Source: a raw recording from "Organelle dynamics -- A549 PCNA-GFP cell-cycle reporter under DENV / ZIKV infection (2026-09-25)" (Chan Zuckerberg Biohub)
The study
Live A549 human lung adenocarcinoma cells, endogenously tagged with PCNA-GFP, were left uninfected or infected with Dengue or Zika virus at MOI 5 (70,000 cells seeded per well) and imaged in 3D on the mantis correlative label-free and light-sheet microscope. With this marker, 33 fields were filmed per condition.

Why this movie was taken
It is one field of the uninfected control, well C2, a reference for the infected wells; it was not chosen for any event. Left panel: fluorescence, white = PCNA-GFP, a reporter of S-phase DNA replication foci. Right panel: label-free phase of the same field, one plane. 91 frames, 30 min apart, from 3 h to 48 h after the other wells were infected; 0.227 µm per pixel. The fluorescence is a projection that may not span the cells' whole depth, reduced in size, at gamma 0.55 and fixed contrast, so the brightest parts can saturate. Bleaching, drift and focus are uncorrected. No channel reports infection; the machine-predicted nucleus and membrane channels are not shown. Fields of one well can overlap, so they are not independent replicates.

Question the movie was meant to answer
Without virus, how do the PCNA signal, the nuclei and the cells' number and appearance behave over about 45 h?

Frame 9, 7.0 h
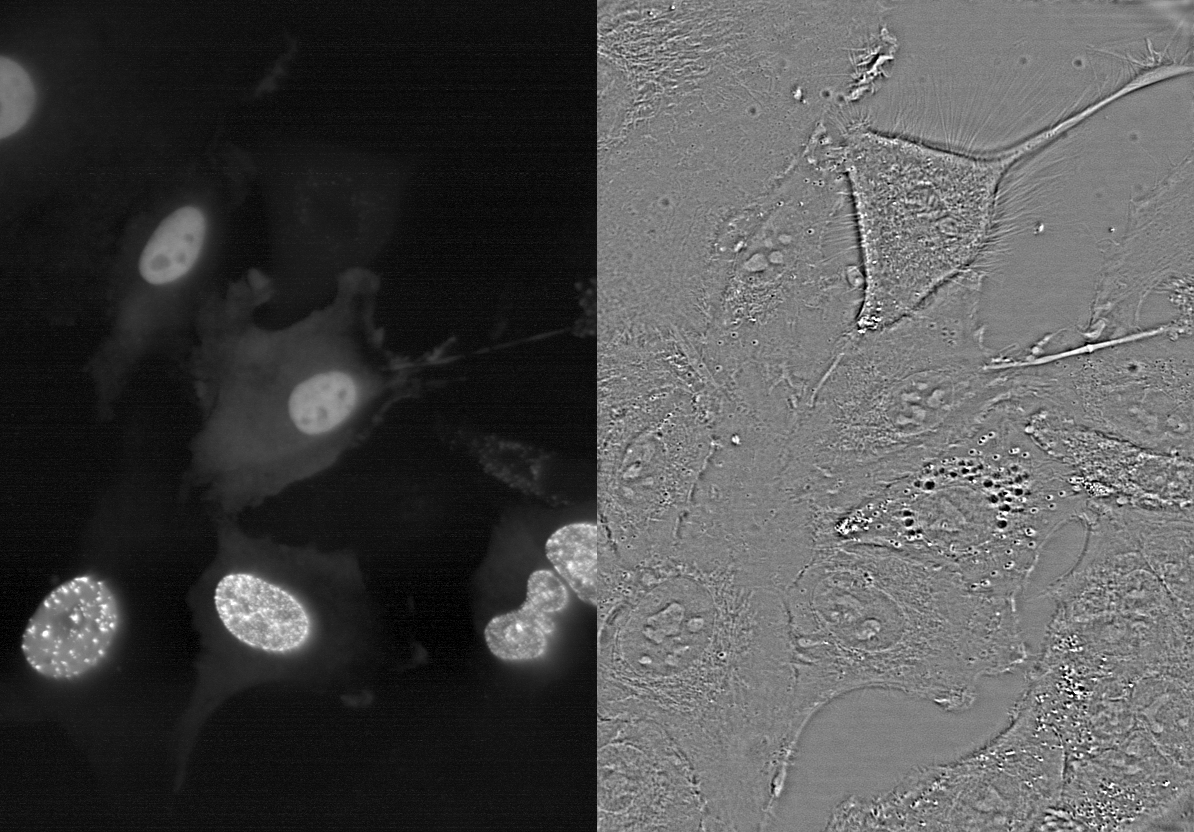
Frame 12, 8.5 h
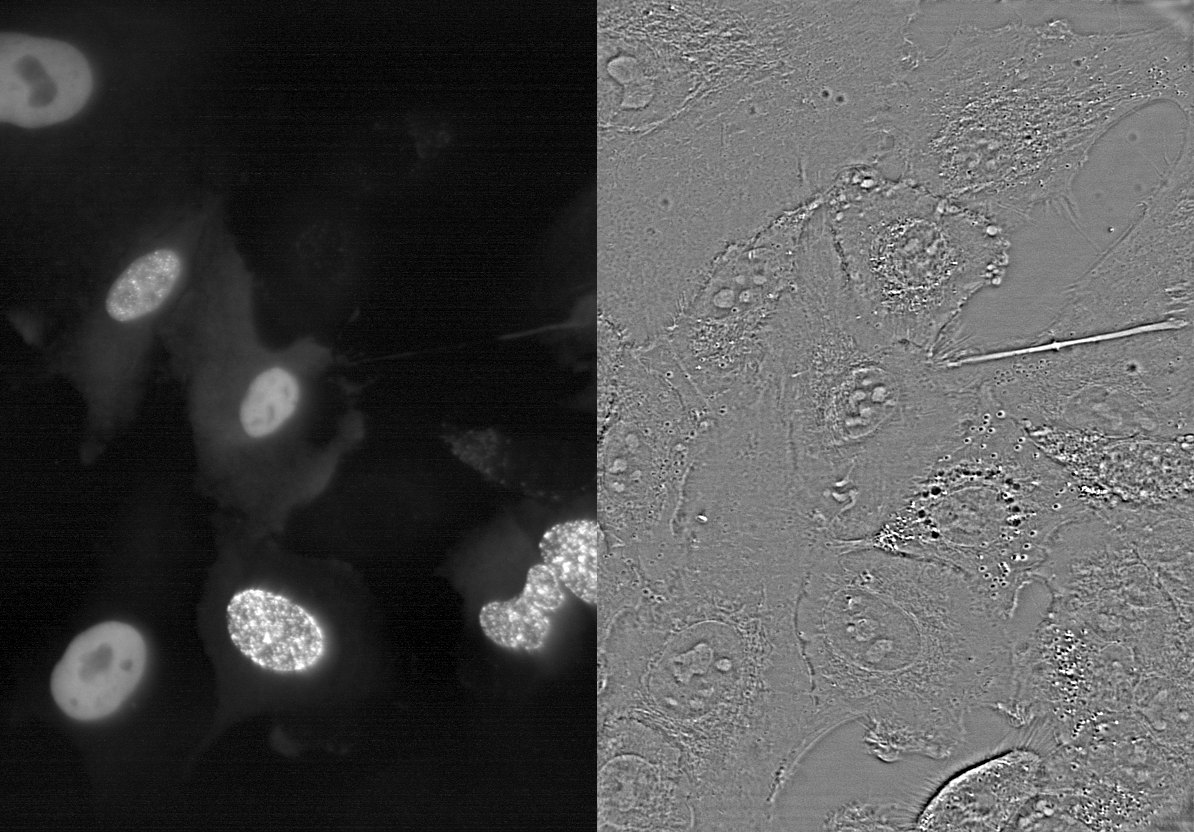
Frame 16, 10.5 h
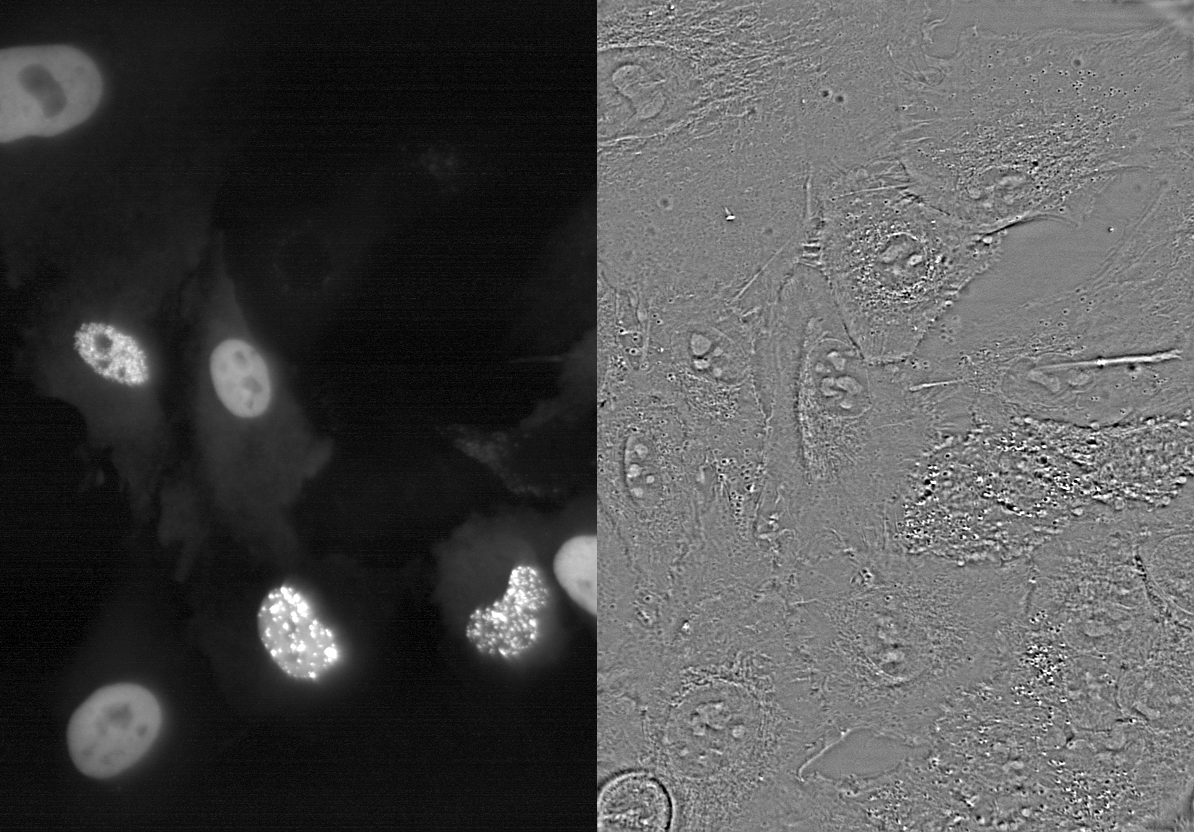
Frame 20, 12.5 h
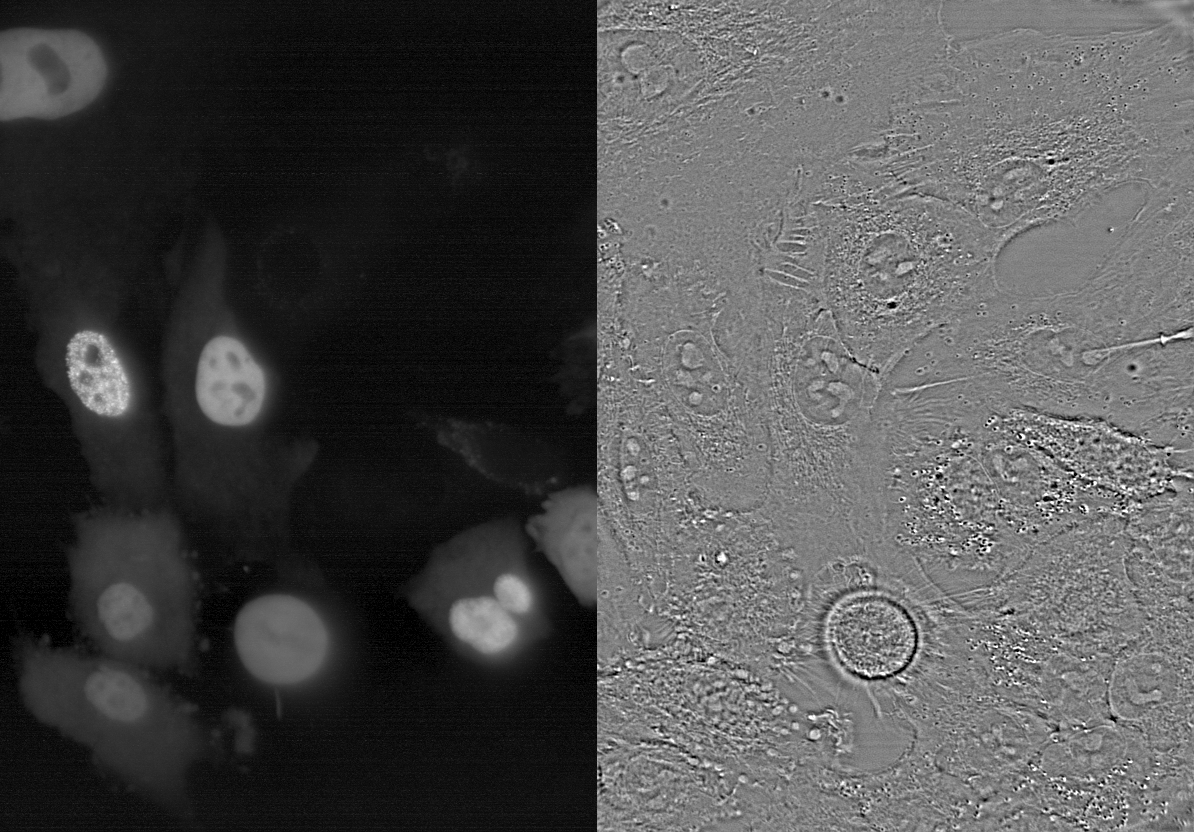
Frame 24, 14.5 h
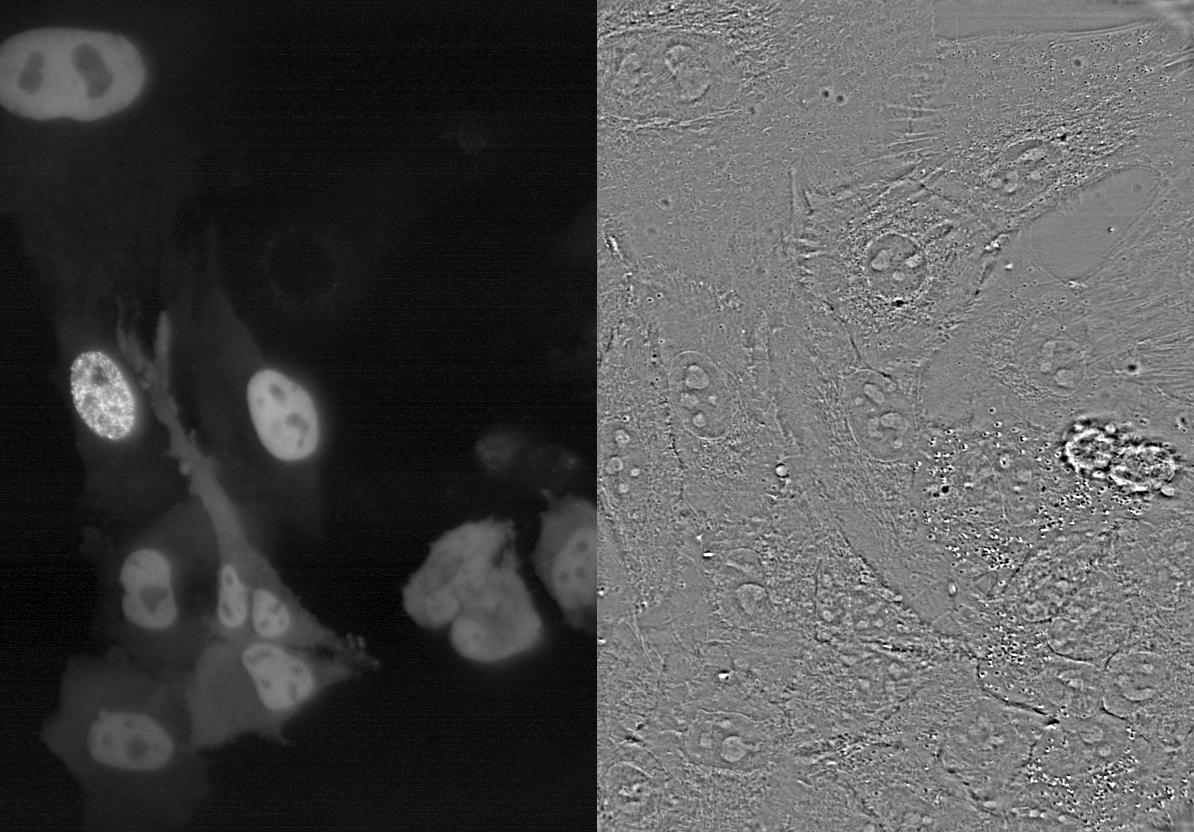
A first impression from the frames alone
Short G2 goes with misshapen daughter nuclei, longer G2 with clean ones. Seen: three cells stayed smooth for about 4 h between their last foci and PCNA dispersal (about 7.5 to 11.5 h, 25 to 29 h, 33.5 to 38 h), and the daughters that could be followed had essentially oval nuclei that imported PCNA promptly. Six cells with a visible G2 of about 0.5 to 2.5 h (small central nucleus, two-lobed edge cell, the two sisters born at 13.0 h, both lobed sisters) all gave at least one dumbbell, multilobed, stalked or slowly importing nucleus. The notes give these timings and outcomes separately but do not compare them. Established: under-replicated or entangled DNA carried into mitosis can cause bridges, lagging chromatin and micronuclei. Inference: these lineages may enter mitosis before replication is resolved, for example through a weak G2 checkpoint. Limits: the six cells come from only two lineages, so lineage could explain everything; sampling is 30 min; faint late foci may be missed. The lower-left nucleus also had a short G2 (about 1.5 h), but its division left the field, so it is an untested prediction.

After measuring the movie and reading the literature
Short G2 does not reliably predict misshapen nuclei
In one field the cells that divided soon after finishing DNA copying gave lumpy daughter nuclei and the slower ones gave smooth ones, but across five fields half of the fast divisions (7 of 14) gave smooth daughters, so the link is not established and may come from a few cell families.

The strongest result is a limit. Across five uninfected fields, 7 of 14 divisions with a G2 of 3 h or less gave a misshapen daughter nucleus, against 1 of 10 with a longer G2 (p=0.08; by family 4/9 v 1/10, p=0.14). Outside the field where the idea arose the counts were 3 of 10 and 1 of 7 (p=0.60). Scoring was not blinded, all fields are from one well, and no DNA or damage marker exists, so cause is untested.

PCNA-GFP forms foci while DNA is copied, becomes smooth in G2, and spreads through the cell at mitotic entry. Texture falls several-fold within one or two frames at the end of S phase, so the timing half of the observation is sound: in the main field short cells took 2.0-3.0 h and long ones 4.5-5.0 h. The shape half holds there for what can be scored (4/4 v 0/3), but those four come from two families. C's granddaughter nuclei cannot be resolved, and F's daughters left the frame.

Elsewhere, a median G2 of 2.5 h over 26 divisions shows that a short G2 is ordinary here. Fields 0138 and 0027 gave smooth daughters after 2.0-2.5 h. In 0235 a nucleus smooth for at least 4.5 h gave a daughter with a lasting stalk. Usable solidity did not follow G2 (rho 0.25, p=0.32), and there was no trend among short divisions (p=0.89).

Some evidence points the other way. The shortest G2 (0384 b, 1.5 h) gave dumbbell and notched daughters from an unlobed mother. Rechecking showed that B2 was a smooth oval before giving a stalked daughter, so 4 of 7 misshapen short divisions were not inherited lobulation. A threshold near 2 h fits 3 of 4 v 5 of 20 (p=0.09), chosen after the fact.

G2 also rises with nuclear area and falls with PCNA brightness, and area separates outcomes about as well as G2 (p=0.09 each). Family clustering, perhaps with cell geometry, is therefore likelier than early mitosis.

Display processing cannot create 2 v 4.5 h. A projection that may miss depth, bright cytoplasm and touching nuclei could distort shape; they did spoil several contours, which were dropped.

The nearest opened paper, PMC6322364, shows that TIAR loss hastens mitosis and raises chromatin bridges. Natural G2 length predicting daughter shape was not found in print, but is not established here. Blinded scoring of all 33 fields, with lineage, area and mother shape as covariates, would settle it.

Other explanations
1) Size and geometry (about 20%, can co-occur): compact, PCNA-bright cells have a short G2 and folded nuclei, large flat cells a long G2 and oval nuclei. For: G2 v area and brightness; area separates outcomes about as well as G2. Against: within short divisions, 4 of 7 clean mothers (3,278-4,196 px) are as small as the misshapen ones (4,056-4,697); area v solidity rho 0.39, p=0.11.
2) Early mitotic entry with unresolved DNA (the reader's; about 15%). For: 0384 b; B and B2 had oval or nearly oval nuclei and then gave lobed or stalked daughters; satellites and stalks; perturbation literature. Against: foci are gone before every timed mitosis, no graded trend (p=0.89), 7/14 short clean, 1/10 long misshapen with G2 >=4.5 h. Never directly tested: under-replication below PCNA-focus detection was not imaged.
3) Reverse direction, lobed mothers dividing early (about 5%). For: C, B1 and 0384 f were lobed first. Against: B, B2, 0384 b, 0384 d were not.
4) Measurement artefact as sole cause of the shape half (about 5%): unblinded scoring, one projection that may not span the cell, bright cytoplasm. It cannot explain 2 v 4.5 h timing, since 30-min sampling gives +/-0.5 h.

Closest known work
Nearest, PMC6322364 (opened, passages): TIAR depletion in HeLa accelerates mitotic entry and more than doubles chromatin bridges; the authors say early entry may interfere with completing replication. Same: early mitosis with segregation faults. Differs: imposed on populations. Left as new, if it held: natural G2 variation predicting daughter nuclear shape. These data do not establish it.
PMC6039720 (opened, passages): PLK1 activity appears when most PCNA foci disappear; CHK1 and p38 inhibition causes premature kinase activation and replication stress. Same S/G2 mark; no link to daughter shape in the passages read.
PMC12008674 (opened, passages): shortening G2 with WEE1 inhibitors delays mitosis in U2OS; a different outcome.
PMC9226383 (opened, passages): DNA synthesis continuing in G2 attenuates ATR arrest under mild stress; bears on replication unseen as foci.
PMC6423720 (not opened, abstract): phase durations vary and are uncoupled.
PMC5464964 (not opened, abstract): endogenous PCNA cell-cycle reporter.
PMC4956615 (not opened, abstract): PCNA retained on yeast DNA destabilises the genome; a lead only.

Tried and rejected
A check gave no output and was rewritten (14). Daughter solidity from all contours (21) merged neighbours; discarded and recomputed (24). Threshold p=0.03 (34) rested on a wrong sister timing; corrected to 0.09 (36, 37). 'Mothers were always lobed first' rejected: 4 of 7 were not (20, 35). Late foci hidden in long-G2 cells not supported: texture stays flat (0.05-0.08), though sub-detection synthesis is possible. F's prediction: daughters leave the frame and no overlapping field was found among the four opened (34). Phase (22) did not resolve C's granddaughter nuclei. Infected fields were not opened, since infection would confound both measures.

